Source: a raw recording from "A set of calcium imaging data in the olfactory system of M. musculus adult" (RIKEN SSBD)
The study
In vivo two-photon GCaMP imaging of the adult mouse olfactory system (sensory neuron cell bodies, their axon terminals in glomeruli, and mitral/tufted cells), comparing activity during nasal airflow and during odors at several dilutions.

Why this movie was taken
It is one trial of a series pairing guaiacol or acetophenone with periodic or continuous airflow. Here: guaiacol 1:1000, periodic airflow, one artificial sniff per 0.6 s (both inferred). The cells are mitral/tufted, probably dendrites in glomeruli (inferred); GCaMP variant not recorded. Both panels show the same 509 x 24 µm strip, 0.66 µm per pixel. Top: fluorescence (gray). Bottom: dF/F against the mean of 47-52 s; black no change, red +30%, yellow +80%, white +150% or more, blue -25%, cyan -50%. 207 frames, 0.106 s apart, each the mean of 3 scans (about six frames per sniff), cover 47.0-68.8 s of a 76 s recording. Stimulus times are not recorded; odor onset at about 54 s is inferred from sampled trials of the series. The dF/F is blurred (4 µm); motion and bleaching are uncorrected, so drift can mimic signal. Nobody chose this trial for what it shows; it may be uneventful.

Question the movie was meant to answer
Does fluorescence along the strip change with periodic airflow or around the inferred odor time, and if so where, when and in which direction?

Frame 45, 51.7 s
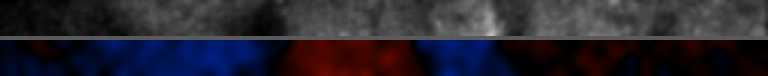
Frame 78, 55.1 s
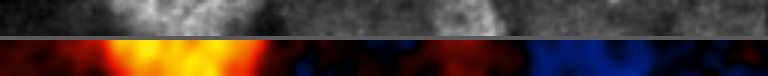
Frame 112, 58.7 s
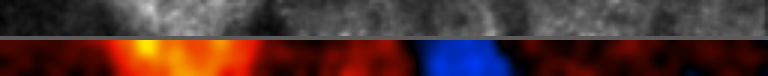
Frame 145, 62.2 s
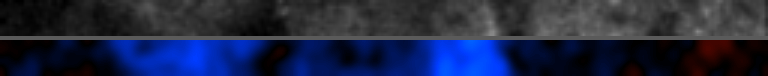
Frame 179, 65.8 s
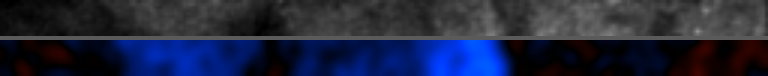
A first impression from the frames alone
Guaiacol reverses the firing order of two glomeruli within the sniff, and the order returns after odor. Under airflow alone the left tufts peak slightly after the narrow patch. During odor they peak before it in nearly every sniff (about 0.06 s lead against about 0.03 s lag, from the notes), and the old order is back by the last sniff. Latency within a sniff is an established candidate code for odor identity. Here the airflow order acts as a built-in reference that the odor re-sorts. Caution: both offsets are shorter than one 0.106 s frame, so they rest on averaging across sniffs. A large transient can also peak earlier without any change in input timing, and the narrow patch is shrinking at the time.

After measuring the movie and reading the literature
Odor makes two glomeruli swap their firing order
In a mouse olfactory bulb, one glomerulus lights up slightly after its neighbor on each puff of plain air, but in both guaiacol trials it lights up first from the second odor sniff on, and the lead is lost when the odor stops.

What cannot be tested comes first: there are no dilutions, amplitude-matched odor sniffs, single scans or flow trace here, and a simple sum of airflow and odor signals failed to predict the timing. The observation is firm; its cause is not.

Under plain pulsed air the left glomerulus follows the narrow bright patch within each 0.6 s sniff, by 32 ms in phase. During guaiacol it leads by 51 and then 71 ms. From the second odor sniff on, peak and half-rise are reversed in 18 of 18 sniffs over two trials, against 0 of 24 sniffs before odor. Successive sniffs sample different phases, so offsets below one frame are measurable, and pre-odor windows of five sniffs stayed between +28 and +35 ms. The cores of the two regions show the same. The first odor sniff is not reversed: half-rise ties and the peak keeps the old order.

The swap has two parts: the left glomerulus moves about 55 ms earlier and the patch 30-47 ms later, while the middle glomerulus nearly doubles its modulation and hardly moves. Acetophenone, which dims the left glomerulus, makes it lag further: 0 of 18 sniffs reversed in two trials. With continuous airflow there is no rhythm before odor, yet the left glomerulus leads at half-rise in 9 of 10 guaiacol pulses, with wide scatter because the patch signal is small. I infer that the odor-period order mostly reflects the odor input's own timing rather than an airflow order being re-sorted.

Kinetics matter more than I first said. In a forward model that includes the three-scan averaging, slower or faster decay shifts onset as well as peak, by up to 36-48 ms. That could explain the patch's half-rise delay, but not the left glomerulus's 62-70 ms at half-rise and 100-105 ms at peak. Stronger drive producing earlier firing remains open.

After odor the lead is lost. In movie 88 the old order is back at once; in 87 the first seconds are a tie and the old order is clear only after 65 s. Both regions also seem later than before odor, but the size depends on the assumed sniff period, so I treat this as a lead only.

Phase advance by odor in mitral cells (PMC7378796) and odor-dependent swaps of glomerular latency rank (PMC12236928) are published. The likely source, Iwata et al. 2017, is known here only by citation. This is one pair of regions in one field: a clear example of a known kind, not evidence for a code.

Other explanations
1. Stronger drive advances phase, no identity information (about 50% as a contributor; overlaps the best explanation). For: LG timing follows its excitation (later when dimmed by acetophenone, earlier when driven). Against it as the whole account: the middle glomerulus raises its modulation 0.041 to about 0.073 and moves 7 ms or less; the patch is delayed 14-43 ms under acetophenone with modulation 0.118 to about 0.108. The decisive matched-amplitude test cannot be run.
2. Indicator or clearance kinetics (10% as main cause, about 35% as a contributor). Tested by a forward model with the 3-scan averaging included: changing decay from 1.0 to 0.1 s moves phase 64, peak 48, half-rise 36, trough 48 ms. So, contrary to my first report, movement of the onset does NOT exclude kinetics, and kinetics could supply the whole patch half-rise delay (24-25 ms). It falls short for LG, whose half-rise moved 62-70 and peak 100-105 ms; the LG decay fitted after odor was 0.22-0.25 s, though decay before odor could not be measured.
3. Projection, averaging, excerpting (under 3%). Both regions come from the same averaged frames, so averaging cannot swap them; scan skew is fixed; gray panel used, not blurred dF/F; no duplicate frames. The excerpt does cut off how long post-odor lateness lasts.
4. Drift or motion (under 3%): the falling patch baseline would bias its raw peak earlier, opposite to what is seen; motion small.
5. Noise at sub-frame timing (under 1%): 18/18 against 0/24.
6. Light leaking from LG would pull the patch toward LG; it moves away. Contaminating surround may pull patch edges early, but the core ROI gives the larger reversal.

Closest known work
Nearest opened: PMC7378796: putative mitral cells fire earlier in the sniff during excitatory odor (207 vs 269 ms), graded with evoked rate; putative tufted cells keep their timing. Same: odor-evoked advance of about 60 ms against the pre-odor rhythm. Different: patch clamp in single cells, no order swap between two glomeruli in one field.
PMC12236928 (opened, passages): onset-latency ranks of two glomeruli swap between two odors; larger responses start earlier. Same: odor-dependent glomerular order. Different: odor against odor, not odor against plain airflow in one trial.
What is left as new: only the within-trial swap against plain pulsed airflow for one pair of regions, and possibly a post-odor lateness of uncertain size.
PMC6597857 (opened, passages): latency diversity with artificial inhalation; clean-air responses too rare to compare latencies.
PMC3610170 (opened, passages) and PMC6397952 (opened, passages): no such comparison in the passages read.
PMC6397951 (not opened): glomerulus-specific onset latencies in juxtaglomerular cells.
Iwata et al. 2017: probable source, not accessible.

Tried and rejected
Rejected as causes: sub-frame noise, saturation, patch drift, lateral motion, duplicate frames, ROI edges.
Withdrawn: my claim that onset movement argues against indicator kinetics (the forward model in a check moves onset too); and my firm post-odor lateness of 50-65 ms (depends on the assumed period).
Failed test: linear sum of airflow and odor-only signals. First motion estimate gave implausible outliers and was replaced by a bounded search with a control. Scripts in checks stopped on code errors and their missing parts were rerun.
Could not be run: matched-amplitude odor sniffs, other dilutions, single scans, flow or valve alignment, reading the source paper.

